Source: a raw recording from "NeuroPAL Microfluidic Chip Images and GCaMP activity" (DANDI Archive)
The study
The authors image the heads of young adult C. elegans in 3D in a microfluidic chip while presenting two odours and a salt. The NeuroPAL strain (OH16230) has a colour code that lets neurons be identified in a separate still image, not shown here. The study asks how activity across identified neurons represents chemical stimuli.

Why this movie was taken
It is one worm of many in the collection, not chosen for what it shows. All neurons carry nuclear GCaMP6s; round spots are nuclei, brighter when calcium rises. Pulses of 10 s: 160 mM NaCl at 19.8-29.8 s, 2,3-pentanedione at 79.8-89.8 s, 2-butanone at 139.8-149.8 s. One grey panel, spinning-disk confocal, 4 volumes/s, 3 averaged per frame (0.75 s a frame), 0 to 179.2 s, cut from a longer recording. It is a maximum projection of 21 planes 1.5 µm apart, so nuclei at different depths can overlap. Pixels 0.267 µm; fixed contrast, gamma 0.7. Motion and bleaching are not corrected, and the worm is only semi-immobilized. Fine specks behind the brain are probably gut granules. The view may be rotated or mirrored; no neuron is labelled.

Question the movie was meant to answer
Does nuclear calcium in head neurons change around any of the chemical pulses, and if so in which nuclei and when?

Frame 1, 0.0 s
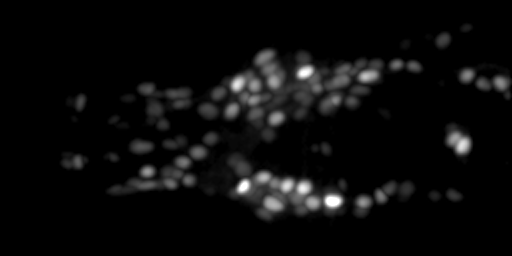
The head ganglia of a young adult worm are at rest with respect to the test chemicals, about 20 s before the salt pulse. Neuronal nuclei flank a dark core that is probably the pharynx, where a few faint nuclei may be pharyngeal neurons. The sparser group toward the presumed nose fits the anterior ganglion. The nucleus-poor gap behind it fits the nerve ring, where neurites synapse, and the dense clusters beyond fit the ganglia that hold sensory neurons, interneurons and motor neurons.

In other work, amphid neurons sample chemicals through ciliated endings at the nose. ASEL responds to salt rises and ASER to falls, while AWC neurons are inhibited by odours such as butanone and fire on removal. Voltage-gated channels then raise calcium, some of which reaches the nucleus and brightens GCaMP6s, so the report is somewhat delayed and smoothed. Interneurons turn these inputs into forward, reverse or turning commands, and they also fluctuate without stimuli.

The nuclei already differ widely: a few in both flanking clusters are very bright, while many neighbours are dim. Some may hold high calcium, but sensor expression or overlapping depths could produce the same pattern, so only changes over time can identify activity.

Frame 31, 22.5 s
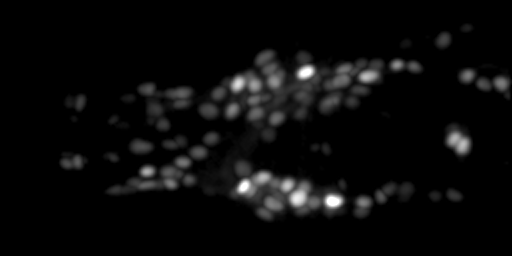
Before any salt arrives, the network switches spontaneously between two opposed activity states. By 3.7-7.5 s, several nuclei that began bright have lost calcium, including one bright cell in each flanking cluster, while two posterior neurons in one cluster and one on the inner edge of the other are high. By 11.2 s the pattern has flipped back, and it holds to 18.7 s. This resembles the forward and reverse command states known from other worms, but which is which cannot be told here. It also shows that some of the initial brightness was calcium rather than expression.

From 21 s, just over a second into the salt pulse, salt both excites and inhibits. By 22.5 s a neuron that was dim at 18.7 s has become one of the brightest in the cluster that holds the two posterior cells, with no equally strong partner opposite. A rapid, one-sided rise suits ASEL, but that identity is a guess. Meanwhile two neurons at matching outer positions in the two clusters lose a third or more of their signal, and a matched anterior pair brightens modestly.

Several first-group neurons also dip but stay bright, so salt has not yet switched the network state. In other work, glutamate from ASEL inhibits the interneuron AIB (PMC6333676), so synaptic inhibition could explain the dip. One pulse cannot exclude coincidence.

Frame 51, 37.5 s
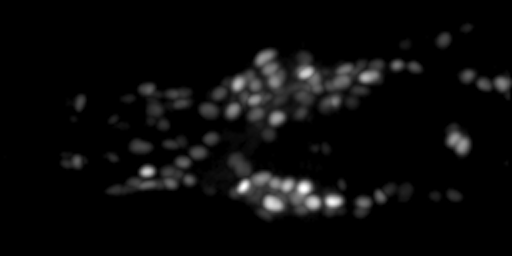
Salt drives a sequence of on-, inhibitory and off-responses, and the network changes state several seconds after it ends. The candidate ASEL neuron peaks at about 25.5 s, fades while salt is still present and is dim by 35.2 s. This transient shape supports a response to rising salt. A neuron in the opposite cluster follows more slowly, climbing from 24.7 s, high at 27.7-30.0 s and then fading; it could be a second sensory cell or an interneuron.

The matched outer pair keeps losing calcium until it has dropped by about 60% at 30.0 s. Both members then turn upward within about 1 s of salt ending and overshoot their earlier level by about 34 s, more strongly in the ASEL candidate's cluster. Inhibition followed by rebound marks a bilateral OFF-type pair, such as AWC or AWB, which fire on odour removal in other work (PMC4577979); ASER alone would not explain both. The anterior pair returns to baseline after salt. One anterior neuron in the ASEL candidate's cluster side climbs slowly to a peak near 34 s, but it had begun to rise with the first state, so salt need not be the cause.

Between 35.2 and 37.5 s, the two posterior cells and the opposite inner-edge cell rise together, while the first group partly dims. This recalls the early 3.7-7.5 s state. Salt removal may have triggered the switch, but its spontaneous precedent leaves chance open.

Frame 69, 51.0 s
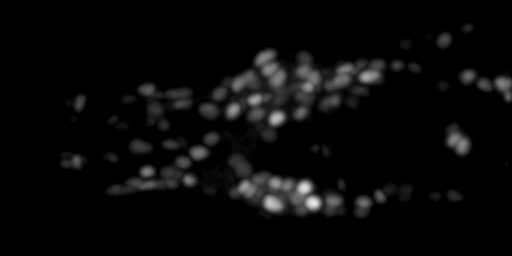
The network completes its switch and then holds the second state for at least 9 s with no stimulus present. The two posterior cells and the opposite inner-edge cell stay high: one posterior cell keeps brightening to about 42 s, and only slight fading follows by 51.0 s. The first group loses calcium in both flanking clusters, mostly by 42-44 s, with the frontmost pair trailing to about 50 s; the slow anterior neuron that rose during salt falls with it. This graded fall fits calcium clearance and slow GCaMP6s decay after these cells stop being driven, probably through mutual inhibition between the two groups.

Other neurons join later. A cell at the far posterior edge flares from about 42 s, peaks near 45 s and has lost over half its signal by 51.0 s, so it is a brief event and not part of the lasting state; it could be a motor neuron, though movement into view is possible. Two neurons in the inner-edge cell's cluster rise between about 44 and 51.0 s, which suggests an evolving sequence. One of them is the cell that had followed the ASEL candidate during salt, so it is not a purely salt-driven cell.

The stronger member of the outer pair fades only slowly, long after salt left. One episode cannot show that salt removal caused this state.

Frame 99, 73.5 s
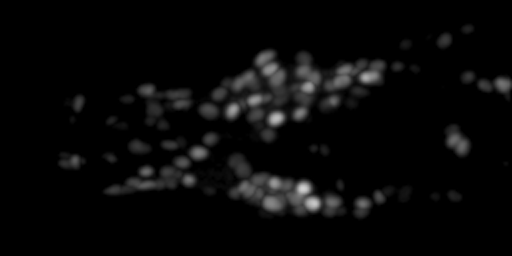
The network stays in its second state without any chemical input, so by 73.5 s this state has lasted about 36 s, far longer than its brief appearance before the salt. The two posterior cells and the opposite inner-edge cell remain among the brightest, and the first group shows no recovery. Recurrent excitation and sustained calcium entry probably maintain this plateau. The two posterior cells sag, the outer one more clearly from about 66 s, while the inner-edge cell holds almost level; this could be adaptation.

Both members of the outer OFF-type pair keep losing calcium, the stronger one faster, as do neurons at the front of its cluster. This decline is too slow to be GCaMP6s kinetics alone, so calcium entry is probably tapering. A far-posterior pair dims steadily by about a quarter while other neurons hold level, so uniform bleaching is unlikely, though a small focus shift could contribute.

The two late-joining neurons near the inner-edge cell stay raised. The pentanedione pulse will therefore meet a network already in this state, unlike the salt pulse.

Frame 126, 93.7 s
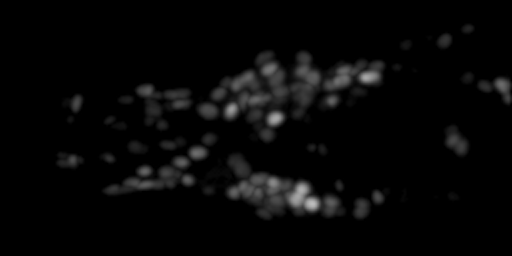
Pentanedione both raises and lowers calcium, without ending the sustained network state. From about 81 s, just over a second into the pulse, the matched anterior pair brightens several-fold, along with two neurons in the front and middle of the posterior cells' cluster and one opposite. They peak within 1-5 s, sag during the odour and largely fade by 93.7 s, suggesting transient on-responses in sensory or downstream cells. The anterior pair rose more weakly to salt, so it may sense several chemicals, or the mechanical effect of the flow switch.

The outer OFF-type pair, still visible at 80.2 s, falls by more than half by 87 s in both clusters. It fell in the same way during salt, in the opposite network state, which strengthens the case for stimulus-driven inhibition, perhaps through cGMP-gated channel closure or synaptic input. This time neither member has rebounded by 93.7 s.

Instead, the ASEL candidate itself brightens between 90.8 and 93.0 s, just after odour removal, again with no equal partner opposite. In other work ASE neurons respond to removal of the odour benzaldehyde, and ASEL does so partly by signals relayed from AWC (PMC4577979). A salt-on, odour-off cell therefore fits ASEL better than AWC, though the identity remains a guess.

The two late-joining neurons dim by 80.2 s, too early to credit to odour, while the inner-edge and outer posterior cells stay high.

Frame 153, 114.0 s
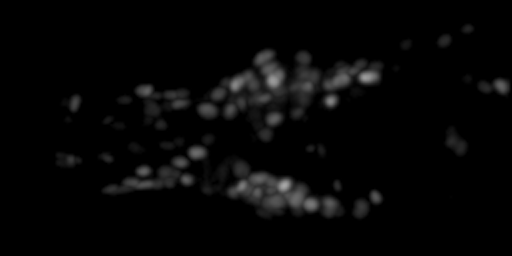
The network leaves its second state after roughly 74 s, with no chemical present: about 21-24 s after pentanedione ended and 26 s before butanone. Until 111.0 s the inner-edge and posterior cells lose calcium only gradually, so the drive sustaining the state may be weakening. Medial neurons that take no part in the switching fade over the same period, however, so a slow focus drift accounts for some of this. Then, within 3 s, the second-group cells fall faster while one mid-cluster neuron beside them, already rising slightly at 111.0 s, and several in the opposite cluster brighten sharply. These are probably first-group cells released from inhibition. Movement alone would not readily explain opposed changes in both clusters. The delay argues against a direct odour response.

The ASEL candidate fades over about 20 s, consistent with a transient off-response. A neuron at the front of the opposite cluster also fades, mostly by 103.5 s. The two late-joining neurons near the inner-edge cell rise again from about 97-102 s, and both dim as the state ends, so they come and go with network activity rather than with odour. The far-posterior edge cell also flares briefly again, at about 94-101 s.

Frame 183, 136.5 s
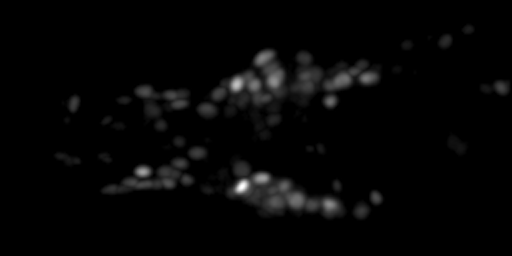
The network completes its return to the first state in under 4 s, then settles into a slowly fading plateau with no stimulus present. By 117.7 s the front neurons and their inner neighbours have brightened in both flanking clusters, as has the first-group neuron behind the two posterior cells. This matched rise suggests left-right pairs recruited together, probably by shared synaptic or gap-junction drive. In other worms, reversal command neurons such as AVA rise this way, but their identity and the behaviour are guesses here. The bright first-group cell of the opposite cluster, prominent in the earlier first states, barely returns, so either the ensemble has changed or that cell has moved partly out of the imaged depth.

An anterior neuron on the posterior cells' side follows more slowly, clearly raised from about 121.5 s and peaking near 130 s, much as it did late in the previous first state; its input may lag or build up. The posterior recruit peaks near 121.5 s and fades, while the frontmost cell of the same cluster stays very bright. One member of the outer OFF-type pair also regains signal slowly, in the inner-edge cell's cluster.

The inner-edge cell and the outer posterior cell lose calcium to low levels. Several medial nuclei outside both groups also fade, so focus drift probably contributes. Butanone, due 3 s later, will meet the first state, unlike pentanedione.

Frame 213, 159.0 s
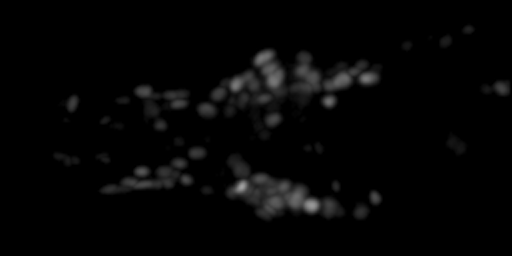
Butanone drives on-, inhibitory and off-responses, and the first network state gives way to a partial second state soon after it ends. By 141.7 s the matched anterior pair gains calcium, stays raised through the pulse and falls by 151.5 s. The same pair rose to salt and pentanedione, in both network states, which favours a stimulus-linked input, though flow sensing remains possible. The outer OFF-type pair dims in both clusters from about 141 s, by roughly 70% in the inner-edge cell's cluster and by half in the other, where it started dim. Both members recover from 150.8 s to their earlier level or above by 155.2 s. This third suppression, with rebound as after salt, makes stimulus-driven inhibition the best-supported response here. The ASEL candidate does not change clearly.

From about 153.7 s, some 4 s after butanone ended, the outer posterior cell triples its signal to become the brightest of its group by 159.0 s. The inner posterior cell, the opposite inner-edge cell and several mid-cluster neurons opposite rise with it, while first-group cells at the front of both clusters and the posterior recruit lose calcium. These are the second-group members, so the network is switching state rather than a lone sensory cell firing. No AWC-ON off-response stands out. Butanone removal may have triggered the switch, as salt removal may have, but earlier switches came without a stimulus.

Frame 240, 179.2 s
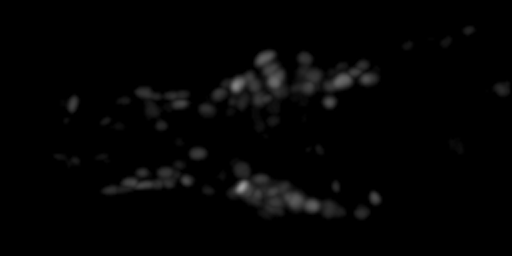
The second state winds down, then the frontmost left-right pair of first-group neurons fires again with no chemical present. The outer posterior cell holds its plateau to about 164 s and loses about half its signal by 178.5 s. The inner posterior and inner-edge cells fade sooner, from about 158 s, as do mid-cluster neurons that rose with them. Falling drive to the whole group would explain the shared decline better than recovery of a single sensory neuron. Some other neurons, at the front and outer edge of the head ganglia, hold much steadier while medial and far-posterior ones have become very faint, so uniform bleaching is unlikely to be the main cause; focus drift probably adds to the medial losses.

The frontmost neurons of both flanking clusters dim until about 175.5 s, then brighten sharply together by 179.2 s, about 29 s after butanone. Shared synaptic or gap-junction drive probably recruits them. Their inner neighbours and the posterior first-group cell have just begun to rise, while the second group is at its lowest since butanone, which fits a restart of the first state, but the movie ends here. This second-state episode would then have lasted only a little over 20 s, against about 74 s before. A small tissue shift is possible, though matched rises favour activity. With each chemical given once, the stimulus links remain provisional.

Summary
The head ganglia combine sensory input with self-sustaining activity. In other worms, amphid neurons detect chemicals at the nose, interneurons turn that input into motor commands, and calcium entering active cells reaches the nucleus with a lag. Here two opposed groups of neurons alternated. The second group was briefly high at about 1-9 s, before any chemical. It returned at 35-37 s, after salt, stayed for about 74 s, probably through recurrent excitation, and gave way to the first group at 111-118 s without a stimulus. A partial second state followed from about 154 s, after butanone, and by 179.2 s the frontmost first-group pair was rising again. On top of this, every pulse suppressed an outer left-right pair and raised an anterior pair, both starting 1-2 s after the valve switched. The outer pair rebounded after salt and butanone but not after pentanedione. One unpaired neuron, the ASEL candidate, rose at salt onset and again after pentanedione removal. Medial and posterior nuclei faded far more than others, so focus drift, more than uniform bleaching, contributes to slow declines.

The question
Yes for timing, only partly for cause. Nuclear calcium changes around all three pulses. Salt: the ASEL candidate rises from 21.0 s and peaks near 25.5 s, a neuron opposite is high at 27.7-30.0 s, the anterior pair rises modestly, and the outer pair falls by about 60% and rebounds from 30.8 s. Pentanedione: the anterior pair and a few cluster neurons rise from about 81 s, the outer pair falls by more than half, and the ASEL candidate rises at 90.8-93.0 s. Butanone: the anterior pair is raised at 141.7-150 s, and the outer pair dims and recovers from 150.8 s; the later rise at 154-159 s belongs to the second group. The outer and anterior pairs answered all three pulses in the same direction across both network states, which makes them the firmest stimulus responses. There was no blank pulse, so flow sensing remains possible, and no neuron is identified.

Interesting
1. Opposed groups switch within seconds, then hold for tens of seconds, with left-right front neurons rising together. This could be forward and reverse command activity persisting in a restrained worm. Two of the switches into the second state came 4-7 s after a pulse ended, but others came with no stimulus. Confidence is high for switching, low for its meaning or trigger. Test: NeuroPAL identification, many randomised pulses, then silencing AVA or gap junctions.

2. The neuron that rises to salt also rises after pentanedione is removed, but not after butanone. In other work ASEL is recruited by removal of benzaldehyde through AWC (PMC4577979), so one taste neuron may carry both signals. Single nuclei in three of four other worms of this collection also rose to salt and after pentanedione. Confidence is moderate for the double response, low for identity. Test: the same pulses with identified ASEL, in worms lacking AWC and in *che-1* mutants, which lack ASE neurons.

3. The outer pair is suppressed by salt and both odours, and in two of four other worms at least one nucleus fell in all three pulses. This fits OFF-type sensory neurons such as AWC or AWB; since only AWC-ON senses butanone and only AWC-OFF senses 2,3-pentanedione (PMC2213652), suppression of both members by both odours would need cross-talk if they are AWC. Confidence is high for the suppression, low for identity. Test: buffer-switch controls, repeated pulses, and *unc-13* or *unc-31* mutants to separate direct sensing from transmitted input.

